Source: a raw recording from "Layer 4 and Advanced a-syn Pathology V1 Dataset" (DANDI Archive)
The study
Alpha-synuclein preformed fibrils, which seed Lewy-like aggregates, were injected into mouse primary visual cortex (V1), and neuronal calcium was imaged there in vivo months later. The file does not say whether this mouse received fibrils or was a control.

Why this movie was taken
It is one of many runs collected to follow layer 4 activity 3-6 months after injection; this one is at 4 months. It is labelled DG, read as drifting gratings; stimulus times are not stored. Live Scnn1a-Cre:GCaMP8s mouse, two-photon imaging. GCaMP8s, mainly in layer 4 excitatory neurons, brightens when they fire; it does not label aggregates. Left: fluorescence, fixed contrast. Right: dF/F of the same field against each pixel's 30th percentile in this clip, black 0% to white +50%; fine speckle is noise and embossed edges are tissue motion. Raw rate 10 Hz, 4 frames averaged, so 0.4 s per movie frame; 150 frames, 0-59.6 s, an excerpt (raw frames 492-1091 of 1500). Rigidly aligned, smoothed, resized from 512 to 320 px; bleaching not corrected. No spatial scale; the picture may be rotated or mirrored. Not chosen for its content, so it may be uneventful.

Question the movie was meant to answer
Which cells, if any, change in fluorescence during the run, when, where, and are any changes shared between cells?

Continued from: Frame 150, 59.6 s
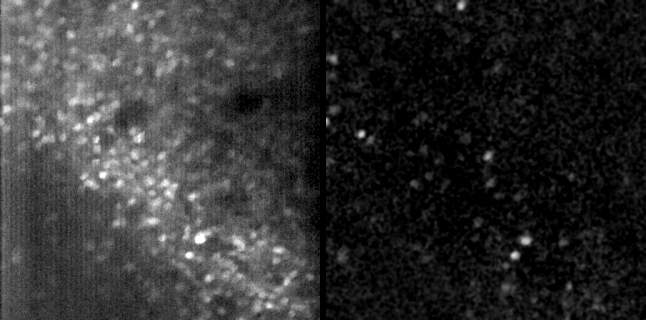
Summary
Layer 4 excitatory neurons in V1 turn thalamic and local recurrent input, checked by inhibition, into spikes. GCaMP8s reports these as calcium rises that fade once firing stops. Here the network stays sparse: most labelled neurons remain near baseline while small, changing sets burst. One soma toward the band's end stays strong at 16.8-19.2 s, and two sparse-edge neurons are bright at about 27.6-31.6 s. A band neuron rises briefly at 34.4 and 36.0 s and then stays up from 37.6 to about 42 s; another is very bright at about 41.6-43.6 s. The longest activations come last: the near-end soma from 45.6 s and two far-end neighbours from about 48-49 s never return to baseline before the clip ends. Weak rises across labelled tissue interrupt near-silence about every 4 s for much of the clip, for example at 13.2, 21.2, 25.2, 29.2, 33.2 and 37.2 s, and usually collapse within one or two seconds. No lasting change in overall network state is evident.

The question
The movie answers most of this. It shows clearly that individual neurons change, when and where: a soma toward the band's end (18.0 s), sparse-edge neurons (28.4 s), the band neuron (37.6-39.2 s), an isolated dimmer-tissue neuron (11.6, 23.6, 43.2 and 55.6 s), and the far-end pair with a neuron beside the band (52.4-53.2 s). Dark surroundings in many of these frames favour real firing. Some changes are shared: at 21.2, 25.2, 37.6, 52.4 and 54.8 s about 17-23 of some 150 active spots rise within one frame, against a chance limit of 11, and many more somata rise than fall. Decays then differ from cell to cell. Measured sideways shift, under one pixel, does not track the lifts, but focus was not measured, so their exact neural share is unknown. Stimulus responses, tuning and effects of alpha-synuclein cannot be judged without stimulus times and treatment identity.

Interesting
1. The lifts follow a cycle of about 4 s, present also after subtracting each soma's surround. Power near 0.25 Hz also appears in the four other grating runs examined, two of them months or animals apart, but not in this mouse's spontaneous run. A repeating grating is the likeliest pacemaker; movement or arousal evoked by it could add. Confidence is fairly high in the rhythm, moderate in its visual origin. Test: align to the stimulus log, with blank-screen runs, running and pupil records, and a calcium-independent red label to track focus.

2. The near-end soma and the far-end pair stay raised for more than 10 s while most cells fire briefly. This could be persistent drive or hyperexcitability; fibril seeding raised activity in layer 2/3 of somatosensory cortex [PMC8643497], but this animal's treatment is unknown. Confidence is high in the sustained signal, low in its cause. Test: follow these cells across sessions and compare activation durations between fibril and control mice.

3. The isolated dimmer-tissue neuron bursts four times at nearly the same point of the 4 s cycle, at intervals near 12, 20 and 12 s, as a cell tuned to one grating direction might. Four events make confidence low. Test: plot its response against grating direction over the full run.

